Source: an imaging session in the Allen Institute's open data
# Inhibitory cells in a running mouse: two cortical sites mostly follow the screen, two mostly follow the body

The mouse in this session hardly stopped. It ran for 92% of an hour, at a median 46 cm/s, and covered about 1.5 km on its wheel. Nearly 300 times it braked almost to a standstill and set off again within about a second. These brief interruptions were major events for the parvalbumin (PV) interneurons of its visual cortex. More than half of the cells became more active at a brake and a quarter became less active. At two of the four sites recorded, the animal's movements accounted for far more PV activity than the moving patterns it was being shown. Yet a cell's response to a brake said little about its response to a long rest, so the familiar contrast between running and sitting describes these cells poorly.

## The cells and the experiment

PV cells are mostly fast-spiking inhibitory neurons that contact the cell bodies of nearby pyramidal cells. They collect excitation from many neighbours and return inhibition, which keeps the local network stable. Other work shows that they are less selective than pyramidal cells but not interchangeable: each most strongly inhibits the cells that excite it and share its visual preferences (Znamenskiy and colleagues, 2024, Neuron). A PV cell therefore offers a rough summary of what a local group of neurons is doing, and of the inhibition that group receives.

Here the PV cells of one adult female mouse carried the slow calcium indicator GCaMP6s. One site in each of four areas was imaged about 11 times a second, each at two depths between 143 and 298 µm, roughly layer 2/3. Of 75 usable cells, 18 lay in primary visual cortex (V1), 19 in the lateromedial area (LM), 12 in the anterolateral area (AL) and 26 in the rostrolateral area (RL). LM is usually placed in the mouse's ventral stream. AL and RL belong to the dorsal stream, associated with motion and action.

The head-fixed mouse had no task. It saw 1,989 one-second displays of bright moving dots, separated by half a second of dark screen. The dots filled the screen, or a circular patch, or both, with patch and background moving in different directions. They varied in speed, density and coherence, the share of dots travelling together. Twelve minutes of flickering spots, called noise below, ended the session.

Responses are given as percentages of a cell's average fluorescence. There were no blank trials, so responses to full-screen dots are measured against trials with only a small patch on an otherwise dark screen.

## V1 and LM follow the dots, AL and RL follow movement

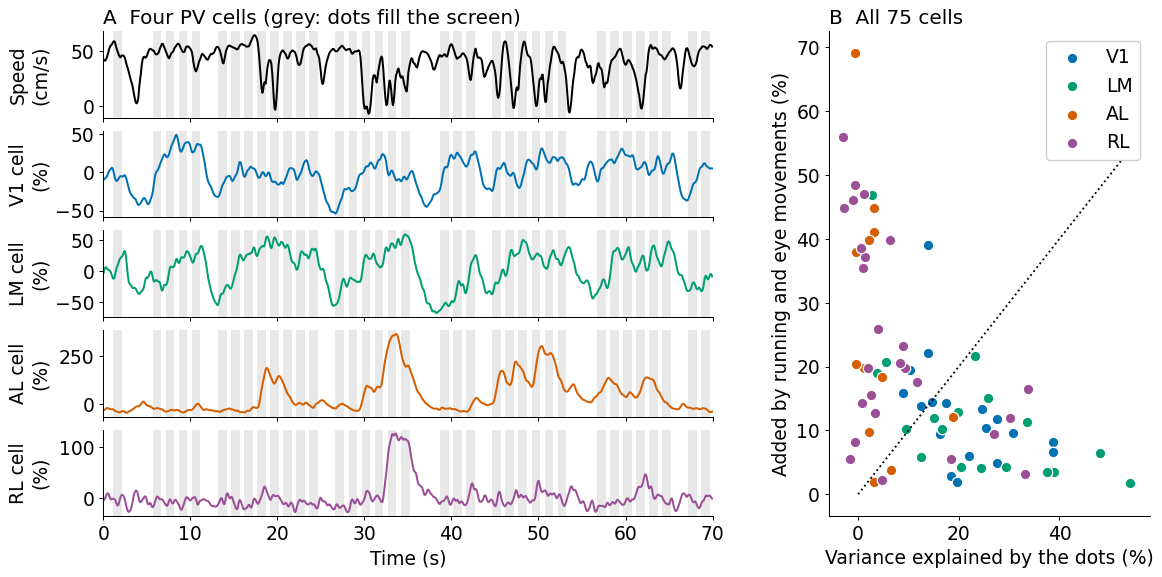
Full-screen dots excited 60 of the 75 cells, by a median 20%. Eleven, seven of them in RL, were less active than with the patch alone, and about half of these seemed to be driven by the patch itself. All four areas received visual drive. In four ten-second pauses with a dark screen, the median cell dimmed by 51% in V1, 37% in LM, 23% in AL and 18% in RL.

In held-out stretches of the session, the dots predicted a median 19% of the variance of V1 cells and 23% in LM, but only 3% in AL and 3% in RL. Running and eye movements added about 10% in V1 and LM, and 20% in both AL and RL. Movement outweighed the stimulus in 29 of 38 AL and RL cells, against 9 of 37 in V1 and LM. The split held at both depths, with or without removal of background fluorescence, and when the mouse's few long stops were left out.

Most of the difference lay on the visual side. Fluctuations tied to the dots were about 14% of mean fluorescence in V1 and LM, but 4% in AL and RL. Those tied to movement were much closer in size, 9% against 12%.

A plausible source of the movement signal is motor cortex. In other mice, a region of secondary motor cortex that controls eye movements sends motor signals to the region around RL and AL (Itokazu and colleagues, 2018, Nature Communications). The weak visual signal may have a duller explanation. The AL and RL sites may have represented parts of space that the screen covered poorly, or that patch and full screen stimulated alike. In the upper RL field, visual responses did fade from one edge to the other. The result describes these four sites, and may not hold for whole areas.

## A one-second brake splits the population

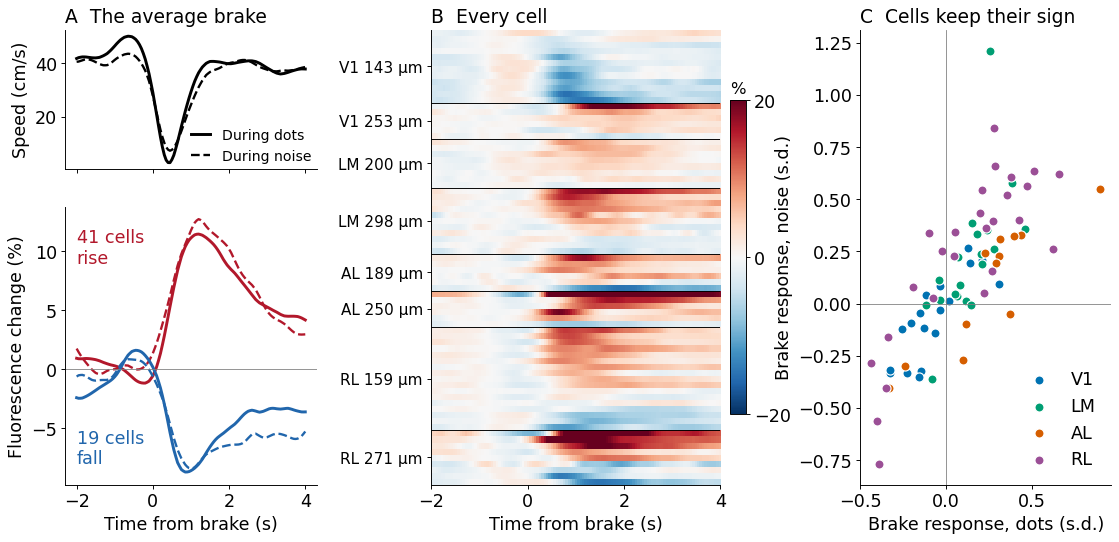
In the average brake during the dots, speed fell from 46 to 3 cm/s and stayed below 25 cm/s for about 0.9 s. Across 230 such events, 41 cells rose and 19 fell, beyond what the stimulus predicted. The typical change was 8 to 9% in either direction, but one AL cell rose by 53% on average. The rising group peaked about 0.7 s after the wheel was slowest.

Rising cells made up 10 of 12 cells in AL, 15 of 26 in RL and 12 of 19 in LM. V1 divided by depth. At 143 µm, 10 of 12 cells fell and none rose. At 253 µm, four of six rose and none fell.

The sign was a stable property of each cell. In 59 further brakes during the noise, 54 of the 60 cells changed in the same direction as before, and response sizes across all cells correlated at 0.77 between the two conditions. The pupil did not widen around those brakes, which argues against a general surge of arousal.

These changes probably have different origins. In about 50 brakes made while the screen was dark or nearly so, the rise persisted. The fall vanished in upper V1, but kept about two-thirds of its size in the other areas. The rise therefore looks like an added motor or bodily input, and the fall in V1 like a momentary loss of visual gain. That would fit the finding that running boosts the visual responses of PV cells in V1, most strongly near the surface (Dipoppa and colleagues, 2018, Neuron).

Braking can also shift the brain under the microscope. A few nearly inactive fluorescent structures changed by up to 7% at brakes, so small responses, and the V1 depth difference, deserve caution. Displacement is a poor account of the rises as a whole, however. All 41 rising cells followed a delayed, calcium-like version of running speed better than the speed itself, and their dynamics outlasted the movement.

## Brakes come with gaze shifts, and differ from rest

Two-thirds of brakes (65%) came with a rapid horizontal eye movement, a saccade, in one particular direction. Chance would give 19%. The rising cells responded to both components. Brakes with the eye in view and no such saccade evoked about half of the response to the two together, and the saccade without a brake about a third.

Even during uninterrupted running, 48 of the 75 cells distinguished the two saccade directions, and 42 of them favoured the one that accompanied braking. In the three higher areas this preference persisted when no background dots were present to sweep across the retina. Other work has shown that V1 receives a non-visual, direction-specific saccade signal from the pulvinar (Miura and Scanziani, 2022, Nature), and that saccades in head-fixed mice accompany attempted head turns (Zahler and colleagues, 2021, eLife). My guess is that many brakes were attempts to turn, and that the PV cells registered the whole manoeuvre. Head and body forces were not measured.

Sustained rest had a different effect. The mouse made only three long stops, of about 25 to 35 s each. In every one, at least 17 of the 18 V1 cells dimmed, by a median 42% overall, although the dots continued. V1 was thus the site most changed by rest, whereas RL cells went both ways. A cell's response to brakes said little about its response to long stops (correlation 0.15). Only about half of the rising cells dimmed in a typical stop, and about a quarter, mostly in RL, brightened in all three. During the single quietest 16 s, with the wheel still and the eye open, 36 of the 41 fell, but in a shorter quiet spell only 24 did.

Three stops are thin evidence, and they included eye closures that may reflect grooming. They do suggest that some rising cells are most active when locomotion is interrupted, less active in steady running, and least active at rest. A single correlation with speed would misleadingly label them as suppressed by running.

## Movement binds one group of cells, but not another

With stimulus responses set aside, cells in the same imaging plane fluctuated together with a mean correlation of 0.23. Cells in different areas correlated at 0.10, and time-shifted traces gave zero. But a cell's behaviour at brakes could matter more than its address. Two rising cells in different areas correlated at 0.24, whereas a rising and a falling cell in the same plane were nearly independent. The strongest pair across areas, one cell in V1 and one in AL, reached 0.68.

The largest shared fluctuation carried 19% of the remaining variance, and each cell's part in it closely matched its brake response (correlation 0.82). Accounting for running and eye movements cut the coupling among distant rising cells from 0.24 to 0.11. This distributed group is therefore probably held together in large part by a common movement-related input.

The 12 cells of upper V1 belonged to a different kind of group. They correlated at 0.43, and still at 0.39 after movement and pupil size were accounted for. The group was not purely local. After the same allowance, these cells correlated at 0.21 with those of upper LM, but at only about 0.05 with AL and RL. Visual input that varies from trial to trial could bind them, helped within V1 by shared local excitation or the electrical junctions known to link PV cells. The overall pattern of which pairs acted together carried over from the dots to the noise (correlation 0.62).

## Coherent motion changes which cells respond

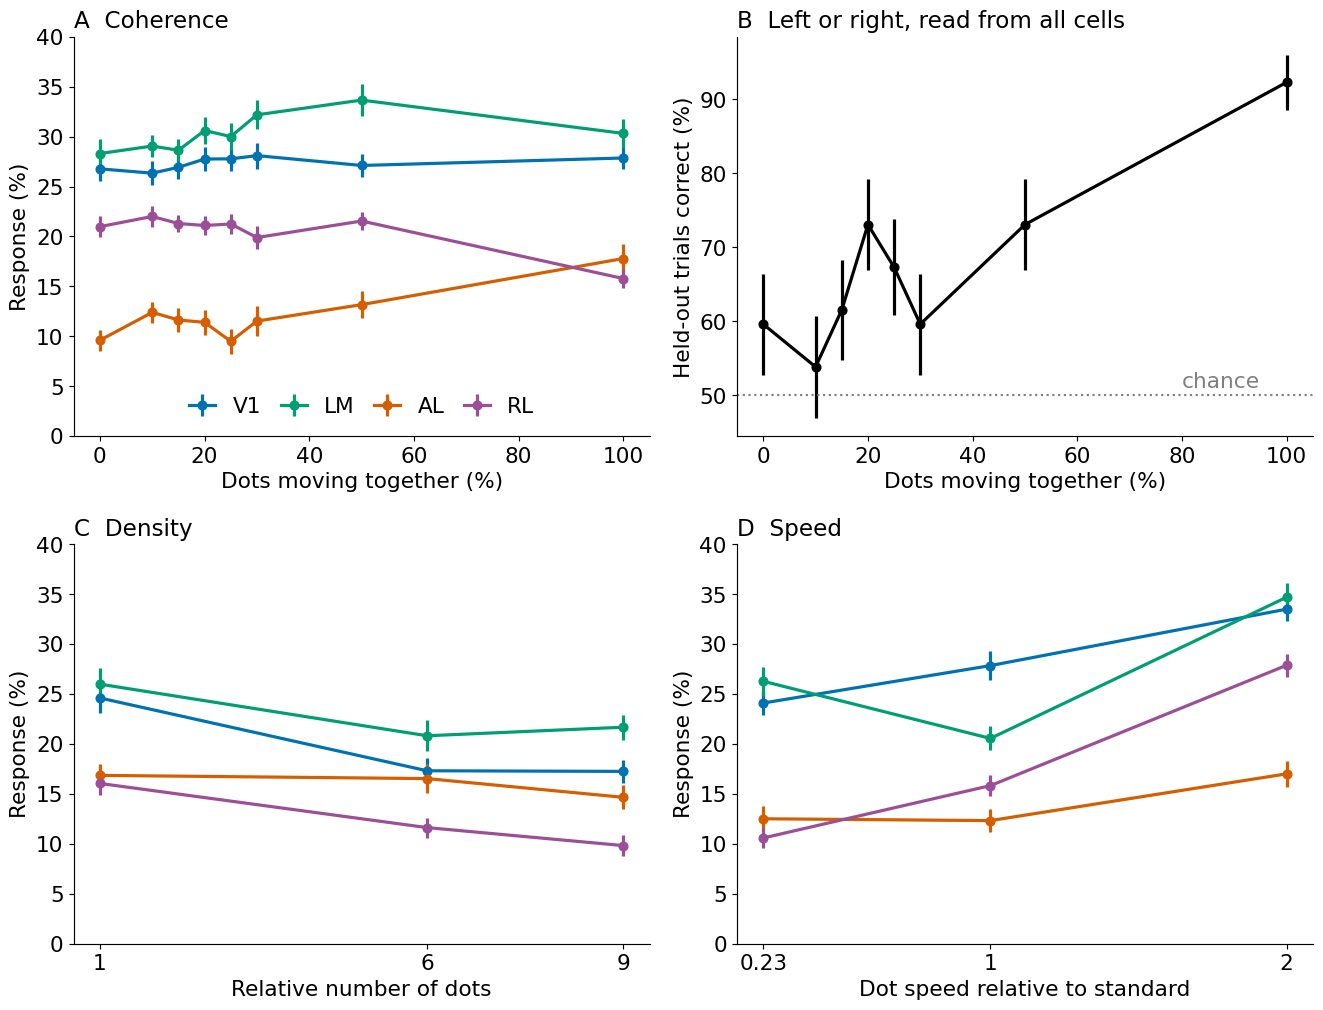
The 60 excited cells responded as strongly to dots moving at random (23%) as to dots all moving together (24%). In V1 and LM the average changed little across coherence. The two dorsal sites changed in opposite directions. Between low and full coherence, the AL response grew from 11% to 18%, most for leftward motion, and the RL response shrank from 21% to 16%. Both changes survived allowance for running and eye movements. The AL result rests on nine cells, but agrees with a survey that found AL more sensitive to coherent motion than V1, LM or RL (Sit and Goard, 2020, Nature Communications).

Beneath the steady average, 36 of the 75 cells distinguished leftward from rightward motion, 16 preferring left and 20 right. These biases were mild: the median excited cell responded about 1.3 times more to its better direction. Together, though, the cells identified the direction on 92% of held-out trials at full coherence, 73% at half coherence and 67% at 20 to 30% coherence. Below that they were not reliably above chance. The eye also followed the dots, so the cells might merely have reported its movement. But they still scored 87% on fully coherent trials without a saccade, and their direction signal did not vary with how fast the eye followed a given display.

This is what pooling would produce. A PV cell that sums many differently tuned neighbours is driven by motion in any direction and keeps a small bias from its uneven sample. Coherence then redistributes activity among PV cells while leaving the total nearly unchanged.

## Fewer dots and faster dots drive PV cells harder

More dots did not recruit more PV activity. The sparsest display evoked a 21% response, and one with nine times as many dots evoked 16%. Of the 60 excited cells, 22 significantly preferred sparse dots and six preferred dense ones. These comparisons hold within a block of trials, since the same standard display evoked 16 to 24% in different blocks. The largest patch alone evoked 84% of the full-screen response, perhaps because it already covered most receptive fields.

One possible reason for the density effect is that crowded dots suppress one another's effects, in the retina, thalamus or cortex, and so reduce the excitation that reaches PV cells. The eye may contribute as well. Dense dots narrowed the pupil by 26% and sparse dots by only 2%, so each dot in a dense display cast a dimmer image. The session cannot separate these explanations.

Speed had the larger effect. The mean response was 19% for slow dots, 20% at the standard speed and 30% at twice that speed. LM was mixed, with seven of its excited cells responding best to the slowest dots. RL was the most consistent. All 17 of its excited cells responded best to the fastest dots, and their response grew 2.6-fold over the range, against 1.3- to 1.4-fold elsewhere. The preference survived allowance for the mouse's own movements. RL's best speed may lie above those tested, which would partly explain why the standard dots accounted for so little of its activity.

## A few cells signal a patch moving against its background

Most cells were indifferent to a small patch of differently moving dots within the full-screen display. Nine responded clearly more, by 4 to 17%, and one responded less. Six of these ten were in LM. For nearly all of the nine, the increase appeared in each of the four pairings of patch and background direction, so a simple liking for the patch's direction cannot explain it. It also replicated in held-out trials.

The increase disappeared at coherences of 20% or less, where patch and background both look like random motion. These cells thus appear to register a local difference in motion. The likely mechanism is release from surround suppression, which is generally strongest when centre and surround match. That remains a guess, because receptive fields could not be mapped and the patch never moved in the same direction as its background.

## The dots move the mouse

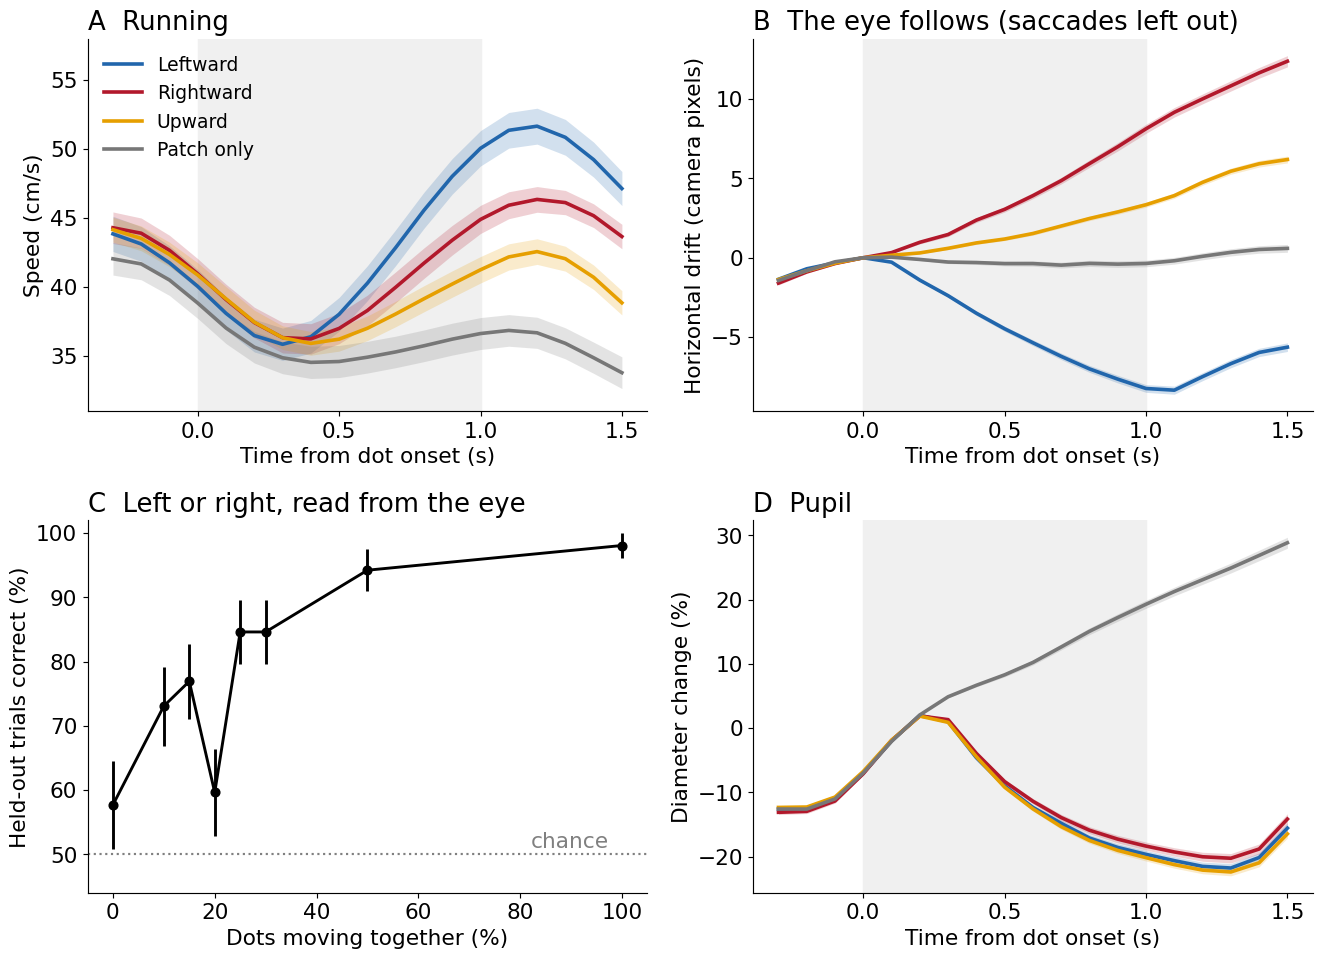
Although nothing was asked of it, the mouse responded to the display. Around the end of a fully coherent trial it ran at 50 cm/s after leftward motion, 45 after rightward, 42 after upward and 36 after a patch alone. In the second that began halfway through a display, brakes were twice as likely when the background was omitted, occurring on 11% of such trials against 5% of the others.

The eye followed the dots, as expected of the optokinetic reflex that stabilises the retinal image. It drifted with horizontal motion, about twice as fast as with upward motion, and saccades carried it back. Following was detectable from 10% coherence horizontally and 20% vertically. The drift alone revealed left or right on 98% of held-out trials at full coherence and 94% at half. It still scored about 75% at 10 to 15% coherence, where the 75 PV cells were near chance. The reflex, which is largely subcortical, was thus a more sensitive motion detector than this small cortical sample.

The pupil mainly reported light. It began to narrow a quarter of a second after full-screen dots appeared, shrank by about 20%, and kept widening when only the patch was shown. Once stimulus and movement were known, pupil size added at most 1% to the variance explained in the median cell of any area. Under such large swings of light, it was a poor guide to cortical state.

Seeing and moving were therefore entwined even in passive viewing. The dots changed the animal's gait and gaze, and inhibitory cells in all four areas changed with gait and gaze. Whether the extra PV activity at a brake dampens the visual consequences of the animal's own movement, or simply mirrors a burst in the surrounding pyramidal cells, is a question that one mouse and one cell type cannot settle.

